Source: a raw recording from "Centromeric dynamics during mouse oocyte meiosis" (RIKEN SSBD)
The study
Confocal time-lapses of mouse oocytes in meiosis, concerning SUMO, PIAS ligases, Sgo2 and PP2A at centromeres, and centromeric cohesion.

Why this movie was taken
It is one of several recordings of oocytes expressing dominant-negative PIAS tethered to kinetochores through CENP-C and a Rec8 fragment. Here the fragment is, by its name, non-cleavable (nc); companion movies use a cleavable one. Rec8 is a meiotic cohesin subunit normally cut by separase, so the pair presumably compares a tether that can be cut with one that cannot; the record does not state this aim. Left: fluorescence, maximum projection of 10 planes 2.6 µm apart; green, mNeonGreen on the fusion; magenta, H2B-mCherry (chromosomes). Right: transmitted light, middle plane only. Field 30 µm, 0.119 µm per pixel; 145 frames about 5.58 min apart, 0 to 803.2 min. Time zero is the first frame; its stage is not recorded. Projection hides depth. Images are smoothed, with fixed contrast, so weak green may be mostly background; bleaching is uncorrected. Seven frames are black (missing). Whole-field jumps are probably re-centring.
Question the movie was meant to answer (inferred): where is the tethered fusion over time, and how do the chromosomes behave while it is expressed?

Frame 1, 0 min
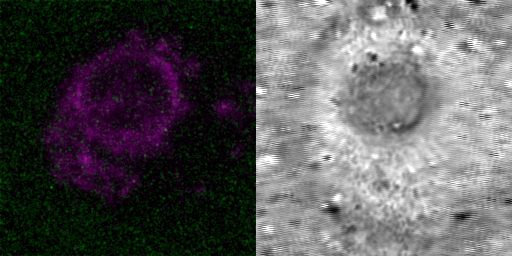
A fully grown mouse oocyte waits in prophase I with a large nucleus, the germinal vesicle. When meiosis resumes, the nuclear envelope breaks down, 20 bivalents condense and a spindle forms. At anaphase I, separase cuts Rec8 cohesin along the chromosome arms, while Sgo2 and PP2A protect centromeric Rec8, so sister chromatids stay paired until meiosis II. The experiment brings dominant-negative PIAS, which should blunt local SUMO ligation, to kinetochores through CENP-C. The linker is a Rec8 fragment that separase presumably cannot cut, so the tether should persist through anaphase.

At this moment the oocyte is probably still at, or very near, the germinal vesicle stage. H2B-mCherry marks diffuse chromatin, with no separate condensed bivalents, and it forms a shell around a smooth sphere about 10 µm across. The transmitted-light disc matches that sphere and is best read as the nucleolus, since a mouse germinal vesicle is roughly twice as wide. Chromatin wrapped around the nucleolus typifies fully grown oocytes that are competent to resume meiosis. I cannot trace the nuclear envelope, so its integrity is uncertain.

The fusion shows no centromeric foci: mNeonGreen speckle is as strong outside the chromatin as over it. It is probably still too scarce to detect, though dispersed centromeres could also be lost in noise.

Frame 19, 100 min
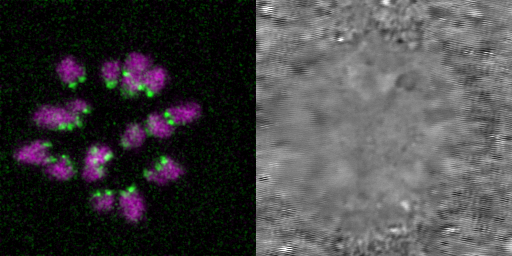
The oocyte has resumed meiosis and reached prometaphase I. The nucleolus is still a sharp sphere at 11 min, but by 17 min only a small remnant is left, inside a dense clump of chromatin with trailing strands, so the first frame lay close to germinal vesicle breakdown. Rising CDK1 activity and condensin probably drive this. By 56-67 min the H2B-mCherry chromatin forms compact, separate bodies, presumably bivalents, though overlap prevents a count of 20.

The fusion appears between 17 and 22 min as foci within the clump, while the chromosomes are still tangled, and brightens until about 67 min. By then the foci sit at chromosome ends, where telocentric mouse chromosomes carry centromeres. The tether is therefore reaching its target; continued translation or centromere compaction could explain the rise.

The chromosomes form a loose ring, mostly with centromeres inward and arms outward. This resembles the prometaphase belt of mouse oocytes, in which chromosomes gather on the spindle surface, round the rim of the future equator [PMC12457643]. A smooth, granule-poor region fits a forming spindle, but microtubules are unlabelled. Through 100 min the clusters loosen, yet many paired foci stay on the same side, suggesting biorientation is not established.

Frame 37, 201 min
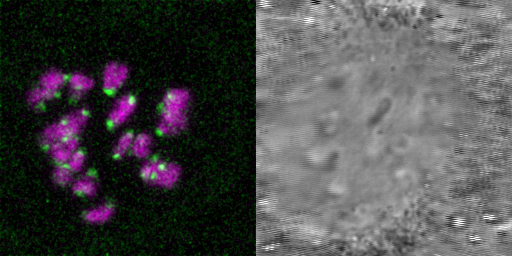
The oocyte is moving from the prometaphase belt towards biorientation, and the clearest change comes late. Until about 184 min the bivalents mostly stay in a ring with centromeres inward, opening into a hollow circle. Unlabelled microtubules probably fill its centre, holding or pushing the chromosomes outward. One central bivalent already has fusion foci at opposite ends at 151 min, but this arrangement is not yet general.

By 195 min, with the centre still hollow, two bivalents on the ring are drawn out into rods with foci at opposite ends and similarly tilted axes. Stretching therefore starts while they are at the rim, and by 201 min the ring has broken up and bivalents are entering its centre. Homologous centromeres are probably being pulled towards opposite poles of a bipolarizing spindle, while arm cohesion below the crossovers resists; spindle elongation is known to stretch homologous pairs this way in mouse oocytes [PMC12457643]. Spindle rotation could also contribute to the changed view. Other bivalents keep foci on one side or overlap, so alignment is incomplete.

The fusion remains at centromeres and homologues remain joined; anaphase has not begun, so tether cleavage is still untested.

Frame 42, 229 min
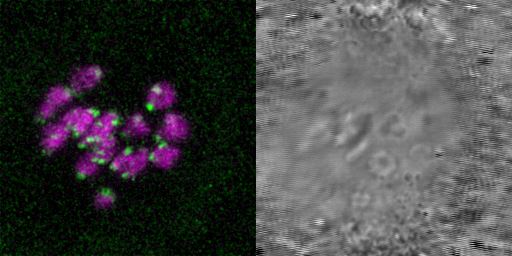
The bivalents are becoming bioriented on a spindle that now seems to have one dominant axis, though they have not formed a metaphase plate. The fastest rearrangement is at 201-206 min, when chromosomes gather in the former hollow. By 212-223 min several lie side by side, elongated along the same oblique axis with fusion foci at opposite ends, and matching rods appear in transmitted light. Opposing kinetochore pulls, resisted by arm cohesion below crossovers, probably stretch them. The recurring shared tilt strengthens the case for a bipolar spindle, although its poles and microtubules are unseen.

Biorientation is still uneven. Positions reshuffle between frames, as expected if attachments are being made and corrected. Some bivalents on one flank look rounder, either less stretched or tilted in depth. One chromosome body stays apart, and at 212, 218 and 229 min its foci face the group, so it has probably not yet congressed.

The fusion remains centromeric and homologues show no collective separation, so this is still prometaphase I.

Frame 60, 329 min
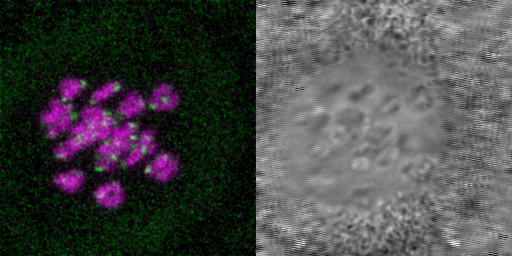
The oocyte remains in prometaphase I, with bivalents moving without settling into a clear metaphase plate. The body that stood apart at 229 min is no longer separate by 234 min, so it probably congressed, but from 234 to 251 min a chromosome lies far out on the opposite flank with its foci facing inward. It is nearer at 262-268 min and has joined the edge of the group by 279 min, so it too probably congressed. Another then lies outside on the first flank at 279 min, and several peripheral bivalents are still apart at 329 min.

By 312-329 min, many central bivalents again share an oblique axis, which favours opposing pulls, but peripheral ones look round. Some may be seen end-on, so a tilted spindle could hide partial alignment. Dominant-negative PIAS could impair attachment or congression, but this movie alone has no control to show that.

The fusion's foci fade gradually, by about a quarter over this interval, while faint mNeonGreen haze rises slightly. Bleaching, depth or redistribution could explain this. Separase cleavage is unlikely because homologues show no collective separation.

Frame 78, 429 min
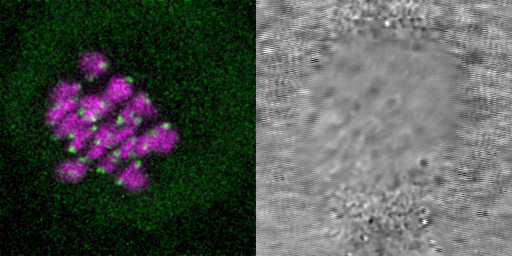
The oocyte is still in late prometaphase I, but its bivalents have become more ordered, and a loose, imperfect metaphase plate may be forming. The shared axis fades around 335-346 min while bivalents change neighbours, recovers by about 351 min, and is clearest at 402-418 min, when many central bivalents lie in parallel oblique rows. By 429 min the group has narrowed along that axis from about 16 to 13 µm and keeps its length of 15 µm across it, as expected when balanced opposing pulls bring bioriented bivalents toward a spindle equator.

Several round bivalents stay at the edge. One pulls away at about 374-396 min, touches the group again at 407-418 min, and stands detached once more at 429 min with a focus facing the group; another stays just off the opposite edge from about 402 min. Such chromosomes could keep the spindle checkpoint active and separase inhibited, though neither is reported here.

The fusion stays in discrete centromeric foci that recover slightly at 407-429 min, so the earlier dimming was probably partly depth or orientation. Homologues have not collectively separated, so the tether is still untested.

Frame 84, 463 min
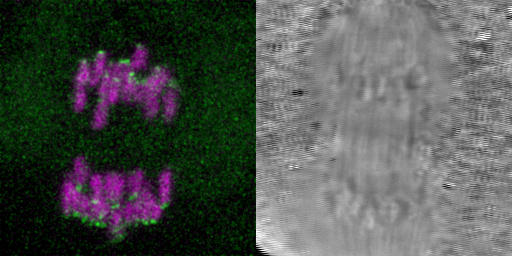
The oocyte has entered anaphase I: homologues separated between 457 and 463 min, within one frame interval. Before that, the outlying bivalents joined the group by 446-452 min, and the set tightened from about 13 to 10 µm along the spindle into a short, thick plate while its axis turned. Microtubules probably balanced their pulls across the bivalents, and linear striations in transmitted light at 457 min support an aligned spindle.

At 463 min two chromosome groups lie about 13 µm apart, with many fusion foci on their poleward faces and arms trailing inward. Kinetochores are therefore leading, as expected once checkpoint silencing activates APC/C and separase cuts endogenous arm Rec8. No chromosome lags between the groups, although both are ragged. The construct has evidently not blocked homologue separation.

The fusion stays at centromeres after separase has presumably acted, consistent with a non-cleavable tether. Its name places the Rec8 fragment between mNeonGreen-PIAS and CENP-C, so cutting should release the mNeonGreen end. Persistence is not proof, because some foci also outlast anaphase I in companion oocytes with the cleavable version. Sister-centromere cohesion cannot yet be judged.

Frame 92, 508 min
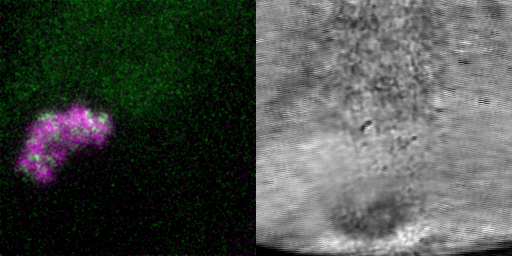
The oocyte has moved from anaphase I to late anaphase or telophase, and the visible chromosome group is probably the set it keeps. The two groups part from about 13 µm at 463 min to 18-19 µm at 469 min, roughly 1 µm per minute, and are at least 21 µm apart at 474 min, when the outer set is half out of view. This is expected when the spindle elongates, with kinetochores leading and arms trailing. From 480 min only one group remains in view. It faces granular cytoplasm with its centromeres, while its arms point toward a smooth midzone and the nearby cell edge. The other set has probably gone toward a forming polar body, since the cell edge bulges round it at 469-474 min, but re-centring or depth then hides it and no finished polar body is resolved.

The retained chromosomes bend into an arc by 485-491 min, then pack into a thick crescent where single arms blur together by 502-508 min, as in telophase compaction.

The fusion stays on the chromosomes as softer, more scattered foci, so the tether persists well beyond anaphase onset. Turning of the crescent may explain the scatter. No loose chromatids are visible, but crowding prevents judging sister cohesion.

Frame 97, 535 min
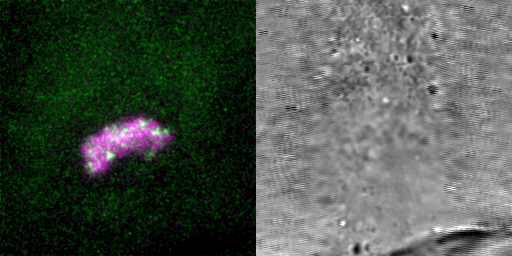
The oocyte is probably passing from telophase I toward meiosis II, keeping its retained chromosomes condensed as one compact mass. Mouse oocytes normally skip nuclear reformation between the divisions because CDK1 activity rises again, and no decondensation is visible here. The H2B-mCherry crescent swings to lie more nearly along the cell edge and narrows, especially from 524 to 535 min. Tighter packing or a more edge-on view could explain this.

A faint mNeonGreen haze now lies on both sides of the crescent, whereas at 508 min it was largely confined to the poleward cytoplasm. Cytoplasm may be refilling the midzone as the anaphase spindle disassembles, but oocyte rotation is equally plausible because the cell edge also tilts. A dark body near that edge disappears by 524 min. It could belong to a forming polar body, but no second chromosome set confirms this.

The fusion persists as discrete foci, some now on the arm-facing side, so centromeres are probably losing their anaphase orientation. No chromatid separates from the mass, but sister pairing remains unresolved.

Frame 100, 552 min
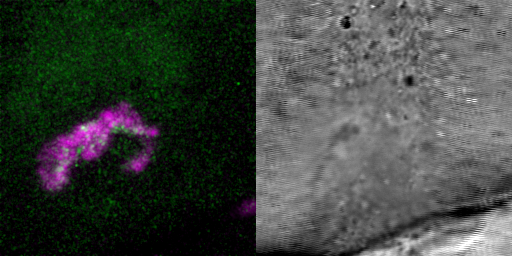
The retained chromosomes are opening out of their telophase mass and probably entering prometaphase II. Between 535 and 552 min the H2B-mCherry crescent lengthens from roughly 11 to 15 µm, and one end curls into a thin hook around a chromatin-free space. The chromosomes stay condensed, so there is still no sign of a nucleus reforming.

The fusion's foci, scattered at 535 min, lie mostly along the concave side by 547 min. Centromeres inward and arms outward recalls the prometaphase I belt, so new microtubules probably fill the hollow and capture kinetochores while pushing arms outward. A turning ring of chromosomes could also give this view, and the microtubules are unseen.

At 552 min a faint H2B-mCherry body comes into view just beyond the cell edge. It is probably the other set in a first polar body, which supports the earlier inference that it had been expelled.

The foci look smaller and dimmer at 552 min; depth, bleaching or loss could explain this. Sister pairing is still unresolved.

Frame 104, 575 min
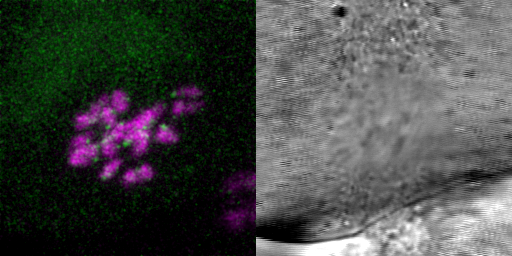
The oocyte is now more clearly in prometaphase II: the retained mass is dispersing into separate, still condensed chromosomes, with no nucleus reforming. The hook detaches at 558 min, the mass becomes a long, branched chain over 20 µm across by 563 min, and it breaks into separate clusters by 569 min. Chromosomes now occupy the former hollow. Growing microtubules probably pull and push them apart as the meiosis II spindle assembles, although rotation of a curved set could exaggerate the spread. The smooth, granule-poor surroundings fit a spindle, which remains unlabelled.

The fusion stays in discrete foci, but these recover only briefly at 569 min and are dimmer again by 575 min, so most of the brightness lost at 552 min, as the mass opened out, does not return. Less crowding of centromeres, bleaching or partial loss could explain this. Two foci on a peripheral cluster face the group at 569 min, while others show no common axis, so biorientation is not evident.

Beyond the cell edge, more of the presumed polar-body set enters view, also in separate bodies.

A two-lobed body at one edge at 569 min appears at 575 min as two parallel rods about 2 µm apart. They could be paired sisters, separated chromatids or two chromosomes; tether effects on cohesion remain unresolved.

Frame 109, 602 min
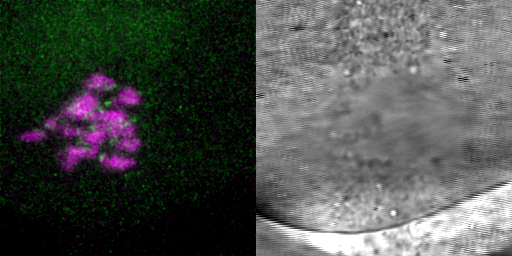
The oocyte is assembling its meiosis II spindle, and the retained chromosomes are gathering across it without forming a stable plate. The fastest change is at 580-586 min, when the stretched set becomes a compact patch. By 597 min most chromosomes form an uneven band, roughly 9 µm wide and 11 µm long, lying across striations in the smooth, granule-poor region. That geometry suggests a spindle roughly parallel to the nearby cortex, with kinetochore pulls and arm-directed pushing moving chromosomes toward its equator. Rotation could explain part of the sudden compaction.

Congression is incomplete. One chromosome body lies apart along the spindle axis at 597-602 min, and the band loosens again, as expected in prometaphase II.

The fusion remains in discrete foci, so the tether persists. Evidence on cohesion is mixed. The two parallel rods of 575 min lie about 3 µm apart at 580 min, at least one with a focus at its inner end; they could be sister chromatids parting or two unrelated chromosomes. At 586 min a detached body carries two nearby foci on its group-facing side, possibly paired sister centromeres. Most others overlap, and no collective sister separation is visible.

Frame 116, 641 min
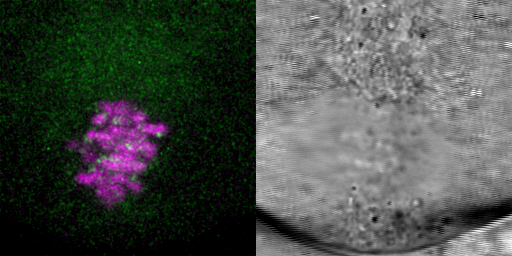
The oocyte is bringing its chromosomes closer to a metaphase II plate, though the plate is still thick and uneven. The chromosome lying apart along the spindle axis at 602 min is nearer by 614 min and indistinguishable from the group by 625 min. Another rod then projects toward the opposite pole and rejoins by 630 min. Kinetochore pulls and attachment correction probably drive these movements. By 636-641 min many chromosomes lie in roughly parallel rows along the spindle axis, forming a band about 10 by 11.5 µm across the smooth, spindle-shaped region beside the cortex. A faint body still lies at one edge.

The gathering argues weakly against wholesale loss of sister cohesion, because lone chromatids cannot biorient normally, but they can sit near the equator. Overlap still prevents identifying pairs.

The fusion stays in small foci within the band, no dimmer at 641 min than at 602 min, so the tether is holding. No collective sister separation is visible. Normal mouse oocytes would arrest at metaphase II, but stable arrest is not yet shown here.

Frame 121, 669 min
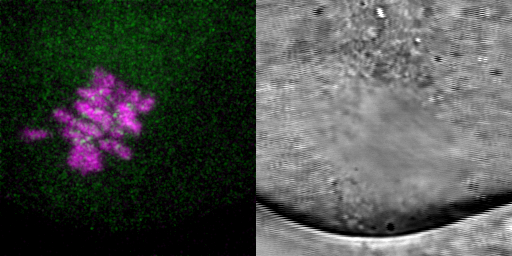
The oocyte has not held its near-metaphase II arrangement: the plate loosens again, and one chromosome body moves out along the spindle axis. No separate body is visible at 647 min; at 653 min one lies about 2.5 µm beyond the group's edge, and nearly 4 µm at 658 min, on the side where a faint body lay at 641 min. By 664-669 min it is a rod aligned with the spindle axis, with a gap of only about 1 µm, so it is already returning. At 653 min a weak fusion focus seems to mark its poleward end, so a kinetochore attached to only one pole may have pulled it out. Either a mono-oriented sister pair or a lone chromatid could do this, so cohesion remains undecided. A rod extended toward the opposite pole at 653 min is back with the group by 658 min.

At 664 min several chromosomes nearest the cortex splay outward with foci at their inner ends, which argues for arm-directed pushing or a partly tilted spindle. By 669 min the rows and the transmitted-light striations share an oblique tilt, so the spindle has probably turned.

The fusion stays in centromeric foci. There is no anaphase II, but also no tidy metaphase II arrest.

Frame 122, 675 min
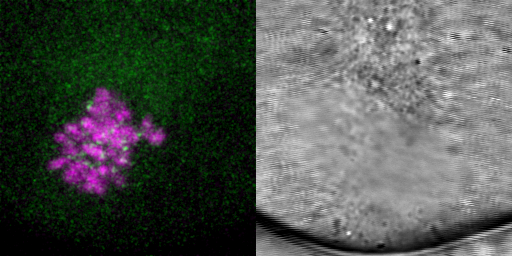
The oocyte is still in unstable prometaphase II: one outlying chromosome seems to have returned while another reaches toward the opposite pole. After allowing for the shift of the whole cell, the rod that lay apart at 669 min is gone from its place. A body now touches the same flank of the group, so the rod probably congressed, having had only about 1 µm left to close, although rotation or movement out of the imaged depth could also explain this. On the opposite flank, a two-lobed chromosome body projects outward, joined to the group only by a narrow neck. Unbalanced kinetochore pulls followed by attachment correction would produce such exchanges.

The parallel rows have given way to a broader, rounder cluster, so the set is either less aligned or seen more end-on. The fusion persists as foci mostly among the inner chromosomes, with arms around the rim. A focus marks the neck, but the projecting lobes show no clear pair of foci, so the body could be paired sisters, separate chromatids or overlapping chromosomes. Cohesion remains unresolved, and no anaphase II is visible.

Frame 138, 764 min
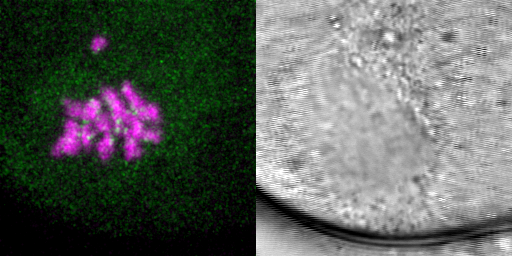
The oocyte is still struggling to settle its chromosomes at metaphase II. Congression in meiosis II normally takes 70 ± 20 min in mouse oocytes [PMC6680117]; here about 200 min have passed since the chromosomes came apart. The projecting body seen at 675 min is indistinguishable from the group by 692 min. A small body then stands off one flank at 697 min, and two lie 3-4 µm off it by 703 min. One points a faint focus at the group as it draws within 2 µm at 736 min and is gone by 742 min, having congressed or left the view. The other stays out for an hour, swinging round as the chromosome rows steepen, as expected of a chromosome held near one pole of a turning spindle. A third emerges on the opposite, cortical flank at 753-759 min and merges with a corner of the band by 764 min.

These bodies look smaller than half a lone bivalent of meiosis I, and any focus resolved is single, which leans toward lone chromatids. Blur and viewing angle leave mono-oriented sister pairs possible.

The rest become better ordered. After splaying at 720 min, they form a band about 9 by 13 µm by 764 min, with fusion foci mostly along its middle and arms extending both ways. Sisters joined only at their centromeres would look like this, which favours retained cohesion for many. The tether persists, and anaphase II has not begun.

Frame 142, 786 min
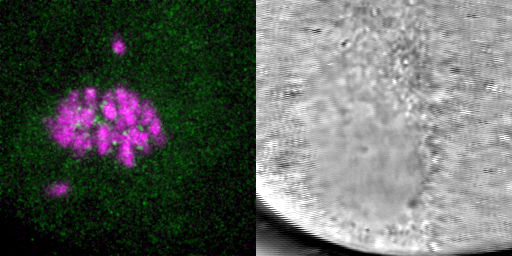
The oocyte is losing alignment at metaphase II again, and chromosome bodies now lie apart on both sides of the plate. The parallel rows hold through 770 min, with fusion foci still along the middle. Between 770 and 781 min a small body appears on the cortical side, near the corner that had taken one in by 764 min, so the same chromosome probably left again. Its gap from the group widens from about 1 µm at 781 min to 2.6 µm at 786 min, as expected if a kinetochore attached to one pole pulled it out; entry from another depth remains possible. The older outlier lies 5 µm off on the opposite side at 781 min, with a focus on its group-facing end, and has closed to about 3 µm by 786 min, so it seems to be starting to congress.

Two small bodies on opposite sides could be separated sister chromatids of one chromosome, but the cortical flank first released a body about 50 min after the older outlier left, and each could equally be a mono-oriented pair. The remaining chromosomes form a rounder, less ordered mass with scattered inner foci, perhaps partly through spindle tilt. The tether persists, and with most chromosomes still together, this is not anaphase II.

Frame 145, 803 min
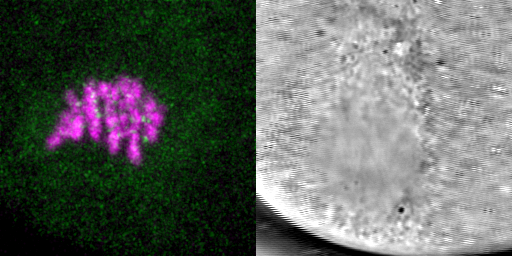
The oocyte has brought both outlying chromosomes back, ending the movie with all visible chromosomes in one thick, imperfect metaphase II band. The older outlier approaches at 792 min, as a chromosome reaches out from the group toward it, and is indistinguishable from the group by 798 min. The cortical one drifts nearly 4 µm off at 792 min, then is about 1.5 µm off at 798 min, with a faint fusion focus on its group-facing end. By 803 min it has probably become the rod projecting from that corner, though movement in depth could mimic either return.

Congression fits mono-oriented sister pairs whose attachments were corrected, but single chromatids can also reach the equator, so the return does not settle which they were.

The chromosomes again form parallel rows along the spindle axis, with ragged edges. The fusion lies mostly inside the band, including two adjacent foci on one flank that may be sister centromeres. The tether has therefore persisted through anaphase I into metaphase II. No collective sister separation is seen, but stable arrest and intact cohesion remain unproven. A companion oocyte with the cleavable tether held a plate about 7 µm thick with no outliers, against about 9 µm here, so persistence of the tether may matter; so few oocytes cannot show it.

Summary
The oocyte completed meiosis I and reached an imperfect metaphase II, using microtubule pulls on centromeres, resisted by cohesin, to sort its chromosomes. It began near germinal vesicle breakdown, with chromatin around a probable nucleolus at 0 min. By 67 min it had compact bivalents, which stayed mostly in a ring with centromeres inward until about 184 min. From 195 min bivalents stretched between opposing foci, but several stayed peripheral, as at 329 min. The last outliers joined by 446-452 min, and homologues separated between 457 and 463 min, presumably after separase cut arm Rec8. One set probably went to a polar body. The retained set stayed condensed, opened into a hooked arc at 552 min, dispersed by 569 min and gathered on a second spindle by 641 min. Individual chromosomes then left and rejoined the group, from 653 min to the end, until all visible ones formed a thick band at 803 min. Anaphase II did not occur.

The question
The movie answers this partly. Location is fairly clear: the fusion is undetectable at 0 min, forms foci from 22 min and at chromosome ends by 67 min, leads the separating homologues at 463 min and remains in foci at 569 and 803 min. It therefore persists at centromeres after anaphase I, though its foci end at about half their early brightness through bleaching, depth or loss. Some foci also outlast anaphase I in companion oocytes with the cleavable tether, so persistence alone does not prove non-cleavability. Chromosome behaviour is also followed: homologues separate, and meiosis II alignment is unstable (653-803 min). One cleavable-tether companion formed a thinner plate, about 7 µm against 9 µm here, with no late outliers, and a second was about 8 µm thick at its end; two other non-cleavable companions stayed looser, at 10-11 µm. This suggests that the lasting tether disturbs meiosis II, but the oocytes are few and spindle tilt affects the measure. The effect on sister cohesion is not answered, because overlap hides most pairs, and no PIAS-active tether is available to isolate dominant-negative PIAS.

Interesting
First, chromosomes repeatedly left the meiosis II plate and returned (653-803 min), over 230 min after the set dispersed, whereas normal congression takes 70 ± 20 min [PMC6680117]. This could mean attachment errors in sister pairs or lone chromatids. The outliers' small size and single resolved foci lean toward chromatids, while foci along the middle of the plate suggest that many pairs are intact. I am fairly sure of the excursions, unsure of the cause. Chromosome spreads with centromere counts, beside cleavable and PIAS-active tethers, would separate these.

Second, the centromere-inward arrangement of prometaphase I seemed to recur as the telophase set opened (547-552 min). Oocytes may reuse arm-pushing and inward kinetochore capture to start each spindle. I am moderately confident for meiosis I and less so for II, since rotation could mimic it. Labelled microtubules and inhibition of chromokinesins such as Kid would test it.

Third, anaphase I began within about 5-17 min of the last visible outlier joining, after edge bivalents had left and rejoined the group since about 374 min. This could reflect checkpoint control despite the construct, but one oocyte cannot distinguish coincidence. Imaging Mad2 and a securin reporter, with and without Mps1 inhibition, would test it.

